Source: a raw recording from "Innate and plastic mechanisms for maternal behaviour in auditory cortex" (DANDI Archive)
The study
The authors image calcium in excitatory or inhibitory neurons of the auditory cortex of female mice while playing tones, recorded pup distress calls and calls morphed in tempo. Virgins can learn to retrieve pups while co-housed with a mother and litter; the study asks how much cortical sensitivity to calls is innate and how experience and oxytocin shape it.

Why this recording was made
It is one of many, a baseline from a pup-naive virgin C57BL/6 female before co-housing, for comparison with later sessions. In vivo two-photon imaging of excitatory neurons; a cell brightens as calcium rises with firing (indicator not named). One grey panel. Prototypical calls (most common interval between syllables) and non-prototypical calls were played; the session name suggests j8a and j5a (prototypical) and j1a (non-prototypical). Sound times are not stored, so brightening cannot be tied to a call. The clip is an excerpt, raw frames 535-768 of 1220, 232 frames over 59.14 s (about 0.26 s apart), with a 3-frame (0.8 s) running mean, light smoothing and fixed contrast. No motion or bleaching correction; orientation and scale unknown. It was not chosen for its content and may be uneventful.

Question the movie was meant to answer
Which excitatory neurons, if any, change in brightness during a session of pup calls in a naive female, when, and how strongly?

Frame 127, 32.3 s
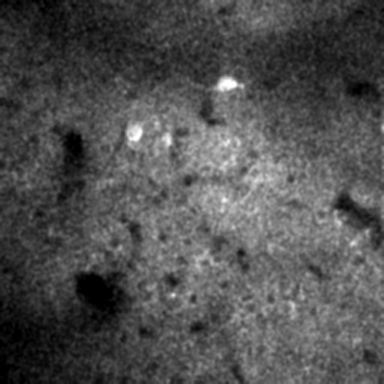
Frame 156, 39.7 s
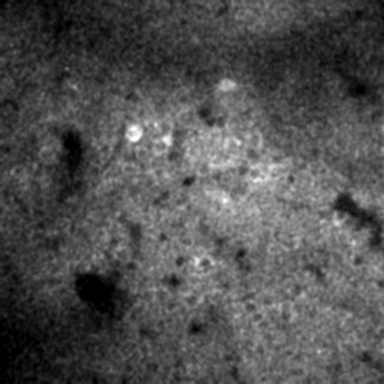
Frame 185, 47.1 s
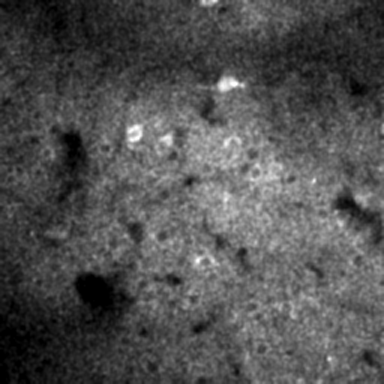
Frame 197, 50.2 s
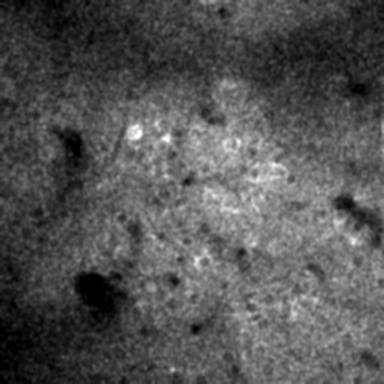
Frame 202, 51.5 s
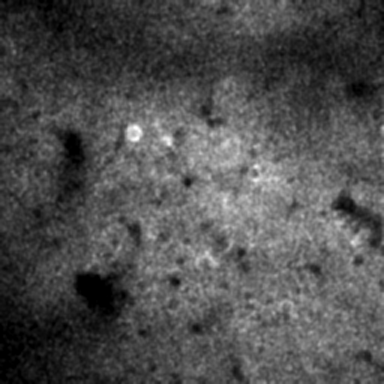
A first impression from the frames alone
The same neuron lights much more of its arbor in its second event than in its first. Seen: at 25.3 s the body, the thick straight process across the vessel and one short segment light up. At 58.1 s the same three parts return, brighter, together with long thin processes on both sides and further fine branches reaching across a large part of the field. Established: back-propagating spikes can admit calcium into dendrites, and bursts tend to invade farther than single spikes. Inference: the second event may be a longer burst or include a dendritic spike, so branch recruitment may be graded. Some distant lines may belong to other cells, including the irregular cell, which rises at the same time.

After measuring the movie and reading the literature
A brighter event reveals more of one neuron
A nerve cell in mouse hearing cortex lights up more of its branches the second time it brightens, but four of the seven fine lines measured were already lit the first time, and the recording cannot show whether the branches gained more than the cell as a whole.

The decisive tests could not be run: there are no unclipped raw frames, no full recording and no depth stack. What follows concerns one neuron, two events in this clip and five weaker ones in a second recording of the same field.

A neuron beside a small vessel brightens at 25.6 s and 58.4 s, each time with a thick straight process and a short lower segment. The first reader saw much more of the arbor the second time and suggested that a longer burst or a dendritic spike recruits branches in a graded way.

The picture is partly right. Of seven fine lines, all seven exceed every quiet window in the second event and four already did in the first; three did not, and two of these were at zero. The thick process and one of the seven lines were, if anything, weaker the second time. Six lines pooled rise from 76 to 154 units.

The question is whether branches gained more than the cell. Body and thick process reach the display ceiling in 16-49% of their pixels at the peaks, so their raw ratio misleads. Pixels that never clip rise 1.33-fold and the short segment 1.45-fold. Relative to these the branches gained another 1.33 to 1.52 times; all four intervals include one, with one-sided P between 0.04 and 0.15. The lines were placed looking mainly at the second event, which favours it.

Across seven events, branch signal proportional to the cell's signal is not rejected against the short segment (p 0.65) or unclipped core (p 0.20). It is rejected against the thick process (p 0.007) and borderline against the soma (p 0.053), both clipped in this movie. The two references less affected by clipping deserve more weight, but they would often miss a mild nonlinearity: exponent 1.5 escapes in half to two thirds of simulations.

So a somewhat stronger event seen through noise and a clipped display is the most likely account (65%), and truly supralinear recruitment is possible (20%). Both events last the same time above half peak, giving no sign of a longer burst, though the 0.8 s running mean would hide one. Processing could therefore have produced the apparent contrast: clipping compresses the brightest parts, averaging blurs duration, and the excerpt holds only two events. A lateral shift is excluded beyond half a pixel; a small depth change is not. That all lines belong to this cell is inferred from timing.

Branches that take up calcium only with bursts are known from layer 2/3, and distance-dependent loss of small events from layer 5. The dataset record does not mention dendrites; the source paper could not be opened. Nothing new is established.

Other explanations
1. Supralinear branch recruitment by more spikes, a burst or a dendritic spike (about 20%). For: 3 of 7 lines only in event 2; relative gain 1.33-1.52; proportionality rejected against the thick process. Against: 3 of 4 intervals at P above 0.05 and all four include 1; lines were placed while looking mainly at event 2; one of seven lines is weaker in event 2; both events last 4 frames above half peak, so no sign of a longer event, though a 0.8 s running mean cannot resolve bursts.
2. Small depth or tilt change (about 7% as main cause). For: parts change by different factors (thick 0.9, short 1.45, right 0.7). Against: shift at most 0.5 px, ordinary image correlation. No depth stack, so not excluded.
3. Lines from other cells (about 7% for the whole effect, more for single lines). The upper-right and left-proximal traces correlate 0.39 and 0.35 with the irregular cell outside the events, but the upper-right streak is only 14-28 at that cell's peaks of 600-980; left-proximal was not checked at those peaks. At 58 s the irregular cell rises only from -240 to +84.
4. Noise alone (under 1%): excluded for the pool (z 4.8 and 9.8).

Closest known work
Nearest, opened (passages): PMC8979587, layer 2/3 pyramidal cells in which some branches take little calcium with one back-propagating spike, but most of those do with a 5-spike burst. Same: branches that appear only with stronger firing. Differs: controlled spikes, many cells.
PMC6974354 (opened, passages): smaller somatic events fall below detection in distal dendrite. Differs: V1 layer 5, soma to tuft, in vivo.
PMC6821494 (opened, passages): most dendritic events in motor cortex coincide with global events; local amplitude modulation not excluded.
PMC5504123 (opened, passages): calcium along layer 5 basal dendrites depends on firing pattern and cell type.
PMC9233502 (not opened, abstract): auditory cortex layer 2/3 tuft and basal dendrites after fear learning.
Left as new: nothing established; at most one further cell, in auditory cortex of a naive female, without spike data.

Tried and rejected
Blind count of arbor area: null windows reached 6947 pixels against 2052 and 2933 for the events; useless. Masks learned from one event: circular, each favours its own.
Raw core scaling suggested excess branch gain (1.77, P 0.003; 1.67, P 0.009 with positions refitted); withdrawn because soma and thick process are clipped.
My earlier statement that only two pieces were undetected in event 1 was too strong: three of seven lines do not exceed quiet windows. My earlier 'constant fraction' held for the short segment only; against the thick process it is rejected.
Soma-area rises at frames 89 and 111 without the thick process: centre about 5-7 px away and half the area; probably a separate small object, but a soma-only event of this cell is not excluded.
Not possible here: unclipped raw frames, the full 1220-frame recording, a depth stack, sound times.

